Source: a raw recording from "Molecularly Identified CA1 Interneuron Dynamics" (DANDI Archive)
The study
Inhibitory interneurons in mouse hippocampal CA1 were imaged by 3D two-photon calcium imaging in a head-fixed mouse on a voluntary treadmill, with subtypes identified by molecular markers where possible, to ask how the activity of different subtypes relates to behaviour.

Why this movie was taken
It is one recording of many, not chosen for what it shows, from an awake male mouse (tg19, 60 days old; group "imvgat") foraging randomly for water. The single panel is an enlarged 46 x 33 pixel patch around the cell body of one interneuron of unknown subtype. Grey level is GCaMP6f fluorescence, brighter when calcium rises with neuronal activity; fine flickering speckle is photon noise. The clip runs 0 to 118.8 s in 175 frames, about 0.68 s apart. The mouse runs (over 2 cm/s) at 15 to 40 s and 74 to 95 s; water comes at 19, 22, 25, 27, 75, 76 and 92 s. Each frame averages 3 raw frames (rate inferred as 4.39 Hz, not the stated 5.80 Hz), with 0.8 px smoothing and 10-fold enlargement, so brief events are blurred. Contrast is fixed. Motion and bleaching are not corrected, so shifts or focus changes may alter brightness. Scale is not recorded; orientation may be rotated or mirrored.

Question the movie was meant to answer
Does this interneuron's calcium signal change over time, and does any change relate to running, rest or water delivery?

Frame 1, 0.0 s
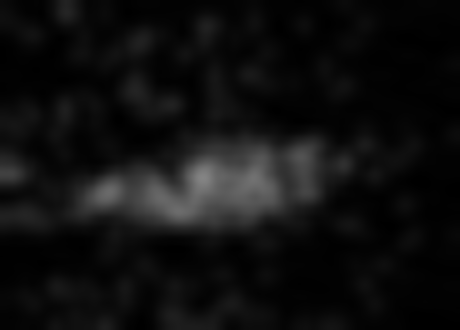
This CA1 interneuron is resting at a modest calcium level before the mouse starts to run: its GCaMP6f signal is dim to moderate, yet clearly above the nearly dark tissue around it. Interneurons like this release GABA onto pyramidal cells or other interneurons, and so help set when and where those cells fire. Their drive comes from local pyramidal cells, CA3 and entorhinal axons, septal and neuromodulatory inputs, and inhibition from other interneurons. When the cell spikes, voltage-gated channels admit calcium, which binds GCaMP6f and brightens it; buffering and pumps then restore the baseline over about a second or more. The signal is thus a slow, smoothed proxy for firing, and many interneurons fire tonically, so a visible baseline need not mean silence.

The soma is elongated, and a weaker signal continuing from one end is probably a proximal dendrite, although a neighbouring process could lie there. Its patchiness in this single frame is mostly photon noise and cannot be read as local calcium hot spots.

The recording now tests whether running, from 15 s, and water, from 19 s, recruit or suppress this cell. In other CA1 work many interneurons rise with locomotion, while some subtypes fall; this cell's subtype is unknown.

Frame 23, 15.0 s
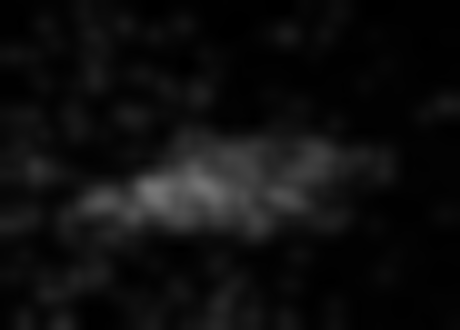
The interneuron's calcium eases slowly downward through the whole rest period and shows no clear transient before running begins. Its somatic GCaMP6f signal is about a quarter lower over the last 4 s of rest than over the first 3 s, a drift spread across many frames and larger than the frame-to-frame flicker. Extrusion therefore probably outpaces entry a little, as expected if the cell is still winding down from activity before the recording started, although that earlier period was not recorded. Bleaching or a slow focus drift could also dim the cell, but its outline keeps the same size and position. Single spikes would probably be lost in the averaging.

There is also no visible ramp ahead of movement, so nothing here suggests that the cell is recruited in preparation for running. The frame at 15 s falls right at locomotion onset, too early to judge a response to running itself.

The tapered extension stays attached to the same end of the soma throughout, which strengthens the reading of a proximal dendrite, while the bright patches rearrange between frames, as photon noise would.

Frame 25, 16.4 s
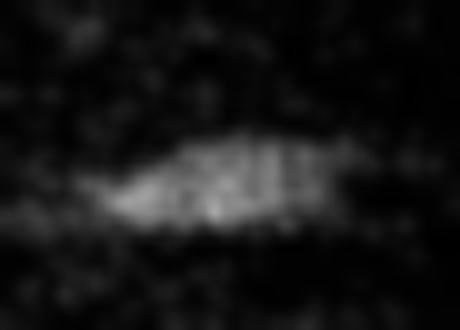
The interneuron's calcium begins to rise as the mouse starts running. Its GCaMP6f signal brightens at 15.7 s and again at 16.4 s, filling the soma more evenly, while the surrounding tissue stays dark. Two successive steps across the whole cell body exceed the flicker seen during rest, so calcium entry probably now outpaces buffering and extrusion, as expected if the cell is firing faster. GCaMP6f sums closely spaced spikes, so a burst or a sustained rate increase would look alike at this stage.

Water first arrives at 19 s, so its delivery cannot have caused this rise. In other CA1 work, locomotion brings stronger septal, cholinergic and excitatory drive to many interneurons; which input acts here is unknown. The main alternative is that brain movement at run onset brought the soma into better focus, which could also brighten it within a second. Whether the rise lasts through the run will help separate the two.

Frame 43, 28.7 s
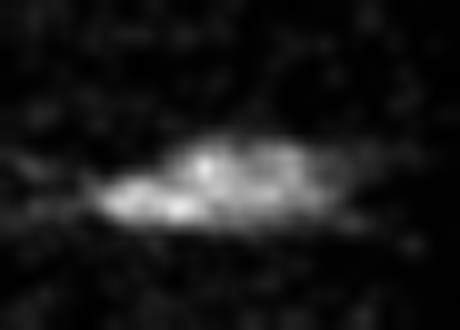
The interneuron holds its calcium at about twice the resting level through the first 10 s of running, then starts a further climb to its highest level so far at 28.7 s. From 16.4 to 25.9 s its GCaMP6f signal fluctuates around a flat plateau without falling back to rest; it is brighter from 26.6 s and clearly brighter across most of the soma at 28.7 s. A plateau this long needs continuing calcium entry, probably from sustained faster firing rather than one burst at run onset. It also makes a brief focus jolt less likely, though a lasting displacement during running remains possible.

The plateau spans the fastest running, about 18 cm/s, whereas the climb begins as the mouse slows, so calcium does not simply follow speed. The climb also starts around the 27 s water, but the frames at 20.5 and 22.5 s, soon after the first two deliveries, show no matching rise. A consistent water response is therefore unsupported; a slower reward effect, arousal or summed excitation could each contribute. Bright patches keep rearranging, so they remain mostly noise.

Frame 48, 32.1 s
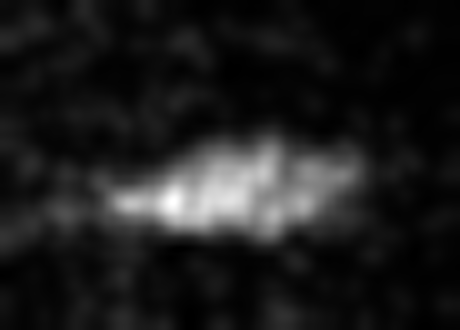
The interneuron's calcium keeps climbing in the later part of the run, although the mouse has slowed to about 6 to 8 cm/s. Its GCaMP6f signal dips at 29.4 s, then rises through 30.0 and 30.7 s and is at or slightly above the 28.7 s level at 31.4 and 32.1 s, about 2.8 times the level just before the run. By 32.1 s the last water is 5 s past, longer than a single brief GCaMP6f transient should last, so calcium must still be entering. Sustained firing during running probably explains this better than one water-evoked burst, although prolonged licking, reward-related modulation or a lasting focus shift cannot be excluded.

The tapering end and middle of the soma are similarly bright on average, while the part nearest the opposite pole is dimmer. The fine speckle rearranges but this gradient persists. It may reflect a thinner or more out-of-plane part of the cell, or cytoplasm beside a nucleus, since GCaMP6f is largely kept out of nuclei; locally higher calcium is possible but unproven. A faint thin process continues from the tapering end at 30.7 and 31.4 s, further supporting a dendrite.

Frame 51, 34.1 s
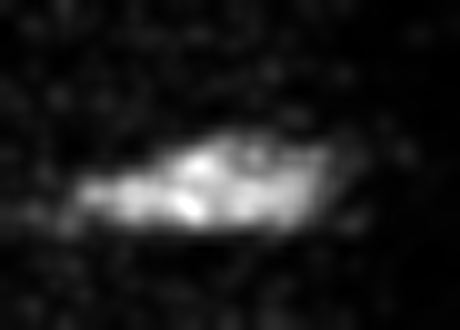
The interneuron's calcium climbs further about 19 s into the run, reaching a new high with no sign of decline. Its GCaMP6f signal eases slightly at 33.5 s, then at 34.1 s stands about a fifth above the 28.7 s level, a gain larger than the usual flicker. The last water is now 7 s past, so ongoing entry of calcium through sustained spiking, probably driven by the running state, fits better than a single lingering reward transient. The mouse is running more slowly than at the start, so the higher calcium does not reflect faster running.

The cell body also sits a little further toward its dendrite side at 34.1 s, by about a twentieth of its length, and its opposite end has faded. The brain is therefore probably moving under the objective during running, so part of this single step could come from a different slice of the soma entering focus. The bright spots lie mid-soma in this frame and do not mark a local calcium rise. The end of running at 40 s will test whether calcium follows locomotion.

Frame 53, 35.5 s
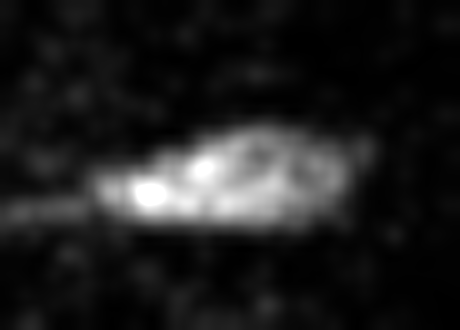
The interneuron keeps its calcium high into the 21st second of running, now more than 8 s after the last water, so sustained spiking tied to the running state remains the best explanation. Its GCaMP6f signal stays strong at 34.8 and 35.5 s, with no clear change across the soma as a whole. The cell body has shifted back away from its dendrite side since 34.1 s without losing brightness, so that displacement was brief and probably does not account for the high level, although focus may still contribute.

At 35.5 s the tapering end holds an intense spot and the wider part of the soma holds dim pockets. The pockets are absent at 34.8 s, so they are probably noise and do not locate a nucleus, and one bright spot in a single frame does not establish a local calcium rise. The thin process beyond this end is now clear, as expected for a dendrite.

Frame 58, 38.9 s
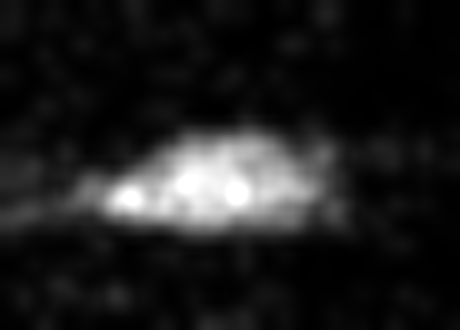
The interneuron's calcium reaches the peak of this run at about 36 to 39 s, shortly before the mouse stops at 40 s. Its GCaMP6f signal rises from 35.5 s to maxima at 36.2 and 38.2 s, dipping slightly in between, and is still near that level at 38.9 s, almost four times the level just before running. The mouse averages only about 6 cm/s here, a third of its early speed, so the cell's calcium follows time in the run better than momentary speed. With the last water nearly 12 s past, calcium must still be entering, so sustained spiking during running remains the best explanation; gradually building drive, arousal or calcium could raise the level. Small shifts of the cell continue, so focus may add to the fluctuations.

The dim pockets seen at 35.5 s do not keep a fixed place, and the soma is largely filled by 38.9 s, which again marks them as noise.

A short, faint extension also appears at the opposite pole at 36.9 and 38.2 s. It may be a second process, which would suit a bipolar-shaped interneuron, but neighbouring neurites could produce it and it does not identify the subtype.

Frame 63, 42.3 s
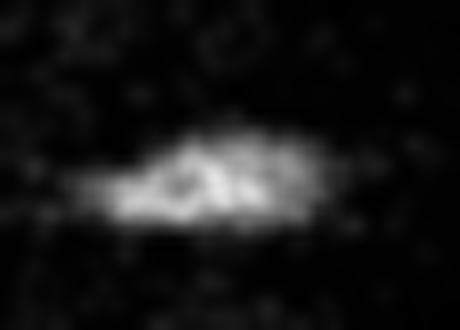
The interneuron's calcium starts a gradual fall as the mouse slows and comes to rest, as expected if the drive that sustained its firing during running is being withdrawn. Its GCaMP6f signal eases in small steps from 38.9 to 41.6 s, starting just before the mouse drops below the running threshold, and is lower again across the soma at 42.3 s. It is then still about three times the level before the run. Pumps and buffering are therefore probably just starting to outpace calcium entry.

If firing had stopped abruptly at 40 s, GCaMP6f would probably have lost more of its signal by now than the roughly 15 percent seen, so spiking may continue into early rest, although slow calcium clearance after a long run could also hold the signal up. The decline supports a link to locomotion and is hard to tie to water, last given 15 s earlier. A focus change as the brain settles could contribute to the last step.

The dim pocket near the dendrite side at 42.3 s is absent at 41.6 s, so it does not establish a nucleus.

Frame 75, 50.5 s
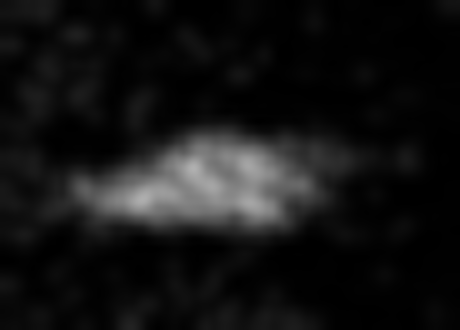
The interneuron's calcium falls slowly in early rest and, 10 s after the mouse stops, has lost only about half of its rise above the pre-run level. Its GCaMP6f signal holds nearly level from 42.3 to 46.4 s, then drops through 47.8 and 49.2 s and is lowest at 50.5 s, still about twice the level just before the run. Raised calcium therefore clearly outlasts running.

Indicator decay alone should not hold the signal up that long, so firing probably continued into early rest before calcium extrusion outpaced entry. Slowly fading arousal or neuromodulatory drive, or small movements below the running threshold, could sustain it; strong buffering or slow clearance after a long run could add to the lag. The soma keeps its outline and position as it dims, which makes lost focus a less likely sole cause. Calcium thus seems to follow a running-related state with a slow offset rather than speed moment by moment, and the second run, from 74 s, can test this.

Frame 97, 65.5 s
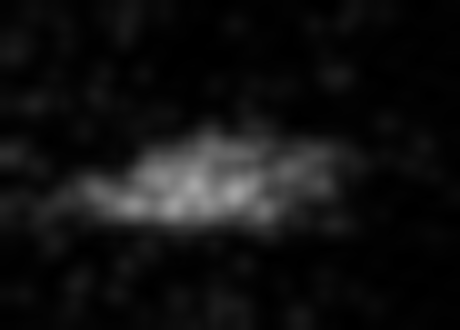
The interneuron's calcium keeps falling through 25 s of rest, unevenly, and does not return to its pre-run level. Its GCaMP6f signal stops falling from 50.5 s and rises a little to about 56.7 s, then declines through 58.0 and 60.8 s to about 65.5 s. That is the lowest level since the run, yet still roughly 1.8 times the level in the last seconds before it.

The small rebound is only slightly larger than the flicker, but could reflect some spiking during rest, without running or water to explain it; small movements or arousal changes are possible. Indicator decay alone is unlikely to give so slow a tail, so residual firing probably fades gradually, though slow calcium clearance after a long run could contribute. Bleaching cannot explain a resting level higher than before the run. The soma and its tapering dendrite keep their outline, arguing against gross loss of focus. The cell therefore enters the next run, at 74 s, from a raised baseline.

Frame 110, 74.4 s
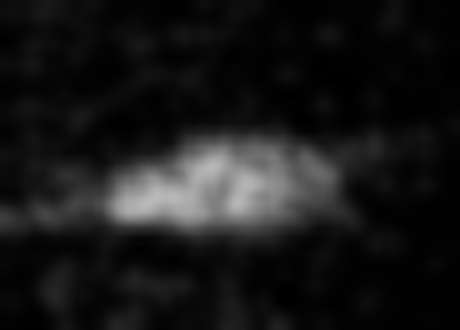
The interneuron's calcium rises again as the second run begins, after staying low through the rest of the pause. From 65.5 to 73.1 s its GCaMP6f signal only flickers around the resting level, dimmest at about 69.6 s, with no ramp before movement. By 74.4 s it is clearly brighter across the soma, especially toward the dendrite side. Calcium entry has probably jumped within about a second, as expected if renewed locomotor drive is speeding up firing.

The rise comes before the 75 s water, so delivery cannot have triggered it, although reward expectation could contribute. A second rise at run onset strengthens the link to locomotion or the arousal that accompanies it.

However, this is one frame, and the dendrite side of the soma looks blunter, with a thin process beyond it more visible. Brain movement may therefore have brought a different slice into focus; a sustained plateau would favour real calcium entry, though a lasting focus shift would remain possible.

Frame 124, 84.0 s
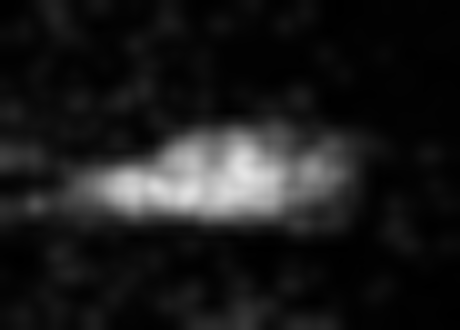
The interneuron's calcium jumps at the start of the second run, sags, then climbs again to a new high for this run at 84.0 s. Its GCaMP6f signal peaks at about 75 to 76.5 s, roughly 1.7 times the level before the run, and falls to a low near 79.9 s that is still clearly above rest. It then rises through 82.6 and 83.3 s and is brightest across most of the soma at 84.0 s. The blunt dendrite side tapers again by 75.8 s while brightness persists, so the onset jump was not a one-frame focus effect, and sustained calcium entry from faster firing fits best.

The jump begins before the 75 s water, but its top coincides with the deliveries at 75 and 76 s, so reward may have added to it. The sag comes while the mouse speeds up to about 10 to 12 cm/s, so calcium again does not follow momentary speed. The 84.0 s level comes 8 s after the last delivery. The first run also climbed late, well past its onset; slowly building drive or arousal, or accumulating calcium, could explain both.

A thin extension at the opposite pole at 75.8 s modestly supports a second process.

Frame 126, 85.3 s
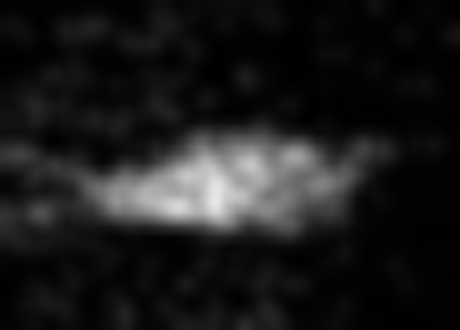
The interneuron keeps its calcium high 11 s into the second run, easing at most slightly from the 84.0 s peak. Its GCaMP6f signal remains strong across the soma at 84.7 s and is a little softer at 85.3 s, mainly away from mid-soma, a change close to flicker. The last water is now 9 s past, so continued spiking during running still explains the level better than a lingering reward response.

At 85.3 s a thin process leaves the opposite pole at an angle, more distinctly than in earlier frames. This strengthens the case for a second neurite and a roughly bipolar soma, though a crossing neighbour remains possible and the subtype stays unknown. On the dendrite side, a faint strand also seems to join the tapering end, perhaps a dendritic branch. Because these processes sharpen while the soma softens slightly, a small focus shift could account for both, so I would not read the softening as reduced firing.

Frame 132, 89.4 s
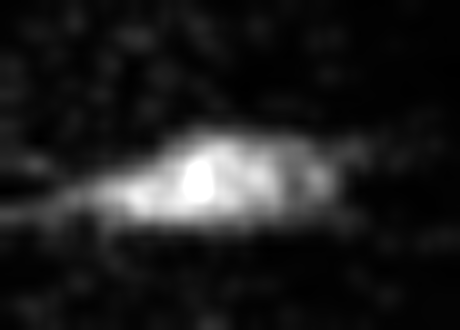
The interneuron's calcium climbs steadily late in the second run and by 89.4 s is at its highest level of this run, close to but slightly below the first run's peak. Its GCaMP6f signal edges up from 86.0 to 88.1 s, then strengthens at 88.8 and 89.4 s to about twice the level before the run, as expected if sustained spiking keeps calcium entry ahead of extrusion. The last water is 13 s past and the next is not due until 92 s, so delivery cannot have triggered this rise, although expectation or arousal could contribute. The mouse runs at about 6 to 10 cm/s, no faster than when calcium sagged earlier in this run.

The half toward the opposite pole stays dimmer at 89.4 s, as it has throughout, so this is a standing feature of the cell or focal plane rather than an uneven gain. Bright spots that jump between frames are probably noise, and a local calcium event is not established.

Two faint strands converge on the tapering end at 86.7 and again at 88.8 and 89.4 s. This supports my earlier suggestion that the dendrite branches near the soma, though one strand could be a neighbour's.

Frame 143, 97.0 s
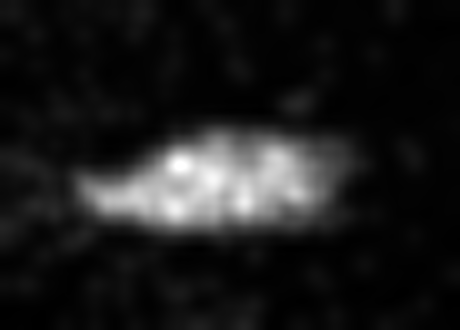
The interneuron's calcium climbs to its highest level of the recording at about 94 s, then begins to fall as the mouse stops at 95 s, probably because the drive behind its faster firing is weakening. Its GCaMP6f signal rises from 89.4 to 94.2 s, marginally above the first run's peak, eases at 95.6 s and is about an eighth lower by 97.0 s, still roughly twice the level before this run. This repeats the late peak and early easing of the first run, and the incomplete drop so far fits continued firing, slow calcium clearance or both.

Water at 92 s brings no distinct step: the soma is unchanged at 92.9 s, and the gain by 94.2 s is under a tenth, on a signal that was already rising before delivery. A small reward contribution cannot be excluded.

The dendrite beyond the tapering end has faded at 97.0 s and that end looks blunter, so a focus shift may contribute to the dimming. Further decline during rest would support a slow offset.

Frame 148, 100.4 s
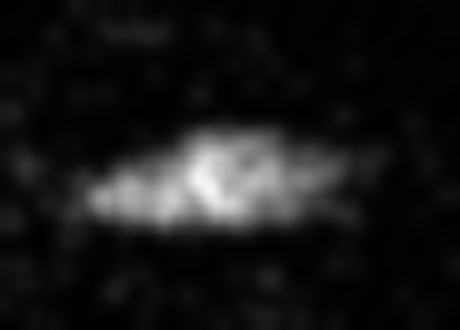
The interneuron's calcium keeps falling in early rest but, 5 s after the mouse stops, is still about 1.7 times the level before this run, so the slow offset seen after the first run is recurring. Its GCaMP6f signal dips at 97.6 s, is slightly higher at 98.3 s, mainly in mid-soma and toward the dendrite side, then is lower across the cell body from 99.0 s and slightly lower again by 100.4 s. Simple indicator decay should have removed more by now, so some spiking probably continues as arousal or other drive fades, although slow calcium clearance after a long run could add to the lag.

The small gain at 98.3 s lasts one frame and is close to flicker, so it is not evidence of a burst. The cell body holds its place through these frames and the faint extension at the opposite pole is visible at 100.4 s while the soma stays dimmer, so displacement does not explain the decline.

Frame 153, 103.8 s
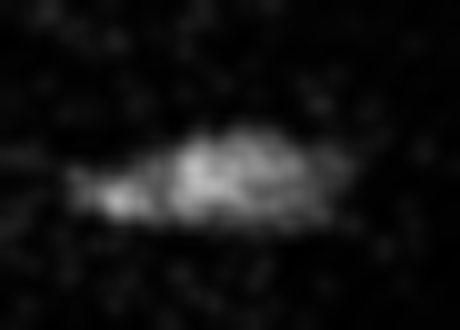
The interneuron's calcium continues its decline and, about 9 s after the mouse stops, has lost most of its rise in the second run. Its GCaMP6f signal holds at 100.4 and 101.0 s, with a brief mid-soma brightening no larger than flicker, then eases through 101.7 to 103.1 s and is clearly dimmer across the soma at 103.8 s, about a quarter above the level before this run. Extrusion now probably outpaces a dwindling calcium entry. Calcium again lagged running by seconds, but this offset is faster: half the fall took about 6 s, against about 8 s after the first run, and that first decline then went on for some 20 s more. Fading arousal with residual spiking could vary in this way from run to run; slow calcium clearance may add to the lag, but a single fixed clearance rate would not give two different time courses.

The last water, at 92 s, is nearly 12 s past, so a simple reward transient is unlikely to set this time course. At 103.8 s the soma narrows before a brighter patch near its dendrite, suggesting a slightly different focal slice that could exaggerate the final step; the decline had already begun.

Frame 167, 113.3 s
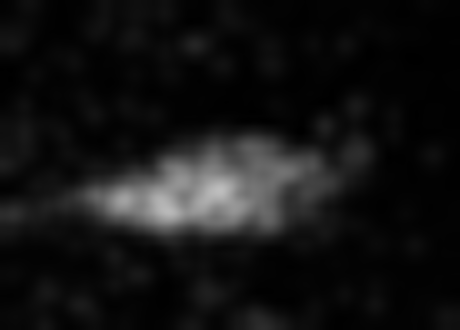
The interneuron's calcium largely levels off 9 to 18 s after the run, so entry and extrusion are probably close to balance again. Its GCaMP6f signal fluctuates from 103.8 to 108.6 s, is dimmest at 109.9 s, then recovers slightly at 112.0 and 113.3 s, mainly toward the dendrite, a gain little larger than flicker. It settles about a fifth above the level before this run and at roughly twice the level before the first one. With no running or water here, continued low-rate firing above the original rest would fit, but incomplete calcium clearance could look the same.

The narrowing seen at 103.8 s is gone by 105.1 s without a return to the running level, so a focal shift did not cause the lower signal. Calcium levelled by about 105 s, 10 s after stopping, whereas after the first run it was still falling at 20 s, so the return to rest is slow both times but not equally so.

Dim pockets toward the opposite pole at 108.6, 109.9 and 112.0 s vary in position and are probably noise. The dendrite is clear again at 113.3 s.

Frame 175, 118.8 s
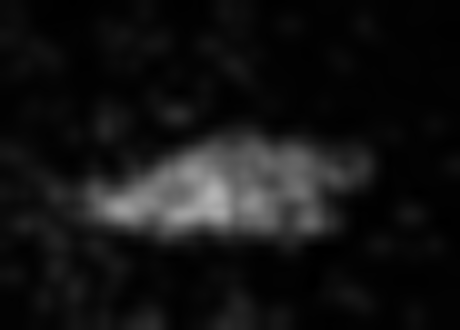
The interneuron ends the recording at a roughly steady calcium level, nearly 24 s into rest, so entry and extrusion appear close to balance. Its GCaMP6f signal from 113.3 to 118.8 s varies little beyond flicker, slightly higher until 116.1 s and softer from 116.8 s. The level is about twice that just before the first run, so the cell has not returned to its original rest. Lingering low-rate firing or raised residual calcium could explain this; bleaching would do the opposite, while a small focus drift cannot be fully excluded.

Over the whole movie, calcium rose at both run onsets, climbed to a peak late in each run and fell slowly afterward, with no consistent step at water. It was not highest when the mouse ran fastest. Sustained firing tied to the running state or its accompanying arousal fits best. Two runs in one cell cannot separate those drives, and uncorrected motion may have shaped the amplitudes.

The dim pocket at 118.8 s lies toward the dendrite, not the opposite pole as before, so it gives no evidence for a nucleus. An extension at the opposite pole, seen at 115.4 and 118.8 s, again supports a second process.

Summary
This CA1 interneuron, which releases GABA to restrain its target cells, changes its calcium level with the mouse's behavioural state. Spikes open calcium channels, calcium brightens GCaMP6f, and buffering and pumps restore the baseline, so the signal is a slow proxy for firing.

Calcium drifted down by about a quarter from 0 to 15 s, then doubled at 15.7 to 16.4 s as running began. It stayed flat to about 26 s, during the fastest running, then climbed as the mouse slowed, peaking at about 36 to 39 s at nearly four times the pre-run level. It fell slowly and unevenly in rest and was still about 1.6 to 1.8 times the pre-run level at 65 to 73 s. The second run brought a jump at 74 to 76 s, a sag to about 80 s, and a climb to the highest level of the movie at about 94 s. Calcium then fell and levelled by about 105 s, at roughly twice the level before the first run.

Sustained faster firing tied to the running state, building within each run and fading gradually in rest, is the likeliest explanation.

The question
The movie answers partly. The cell's calcium clearly changes: it is lowest in the first rest (11 to 15 s), lower in later rests (65.5 and 118.8 s) and highest late in running (38.2 and 94.2 s). Both rises start at run onset (15.7 and about 74 s), before water arrives, and both falls accompany slowing or stopping. Position varies by only about a twentieth of the soma's length and its outline hardly changes, so motion is unlikely to explain swings of two- to fourfold. In other work, a majority of CA1 PV and SOM interneurons are positively modulated by running speed and a few percent negatively (PMC10808551). This cell rises with running, but within a run its calcium does not follow speed.

Water gives no consistent step: 20.5, 22.5 and 92.9 s show no distinct rise. However, the climb from about 27 s begins near the 27 s delivery, and the peak at 75 to 76.5 s coincides with two deliveries. Because all water came during running, a reward effect could be hidden.

Two runs in one cell, only coarse 4 s speed averages and no arousal measure leave the cause uncertain.

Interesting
1. Calcium rises within about a second of run onset but is slow to fall. Half the fall took about 8 s after the first run and 6 s after the second, and the first decline continued for more than 25 s. Another recording from this mouse, of a similar-looking interneuron, shows a decline lasting over 60 s of rest. Lingering arousal or neuromodulation may sustain firing, or clearance may be slow. The asymmetry is fairly certain, its cause is not. Pupil tracking, cholinergic blockade and electrical recording alongside imaging could separate these.

2. Within each run, calcium peaks about 20 s after onset, although early in the first run the mouse averaged 18 cm/s and near the peak only about 6. Drive or arousal may build up, calcium may accumulate, or earlier water may have a slow effect. The late peaks are fairly certain, the cause is not. Many runs, regressed on speed, duration and water with a calcium-insensitive reference fluorophore, would test it.

3. The resting level is not fixed: it is higher after each run than before it, roughly doubling over the movie. This is opposite to bleaching. Residual firing or calcium is likely, but focus drift is not fully excluded. Longer rests between runs would show whether it returns.

4. The soma is elongated, with two faint strands meeting its tapering end (89.4 s) and a process at the opposite pole (85.3 and 118.8 s) that recurs in all parts of the movie. This suggests a roughly bipolar interneuron, with moderate confidence, because neighbours could mimic either process. A high-resolution volume of the cell, followed by marker staining, would test its shape and subtype.

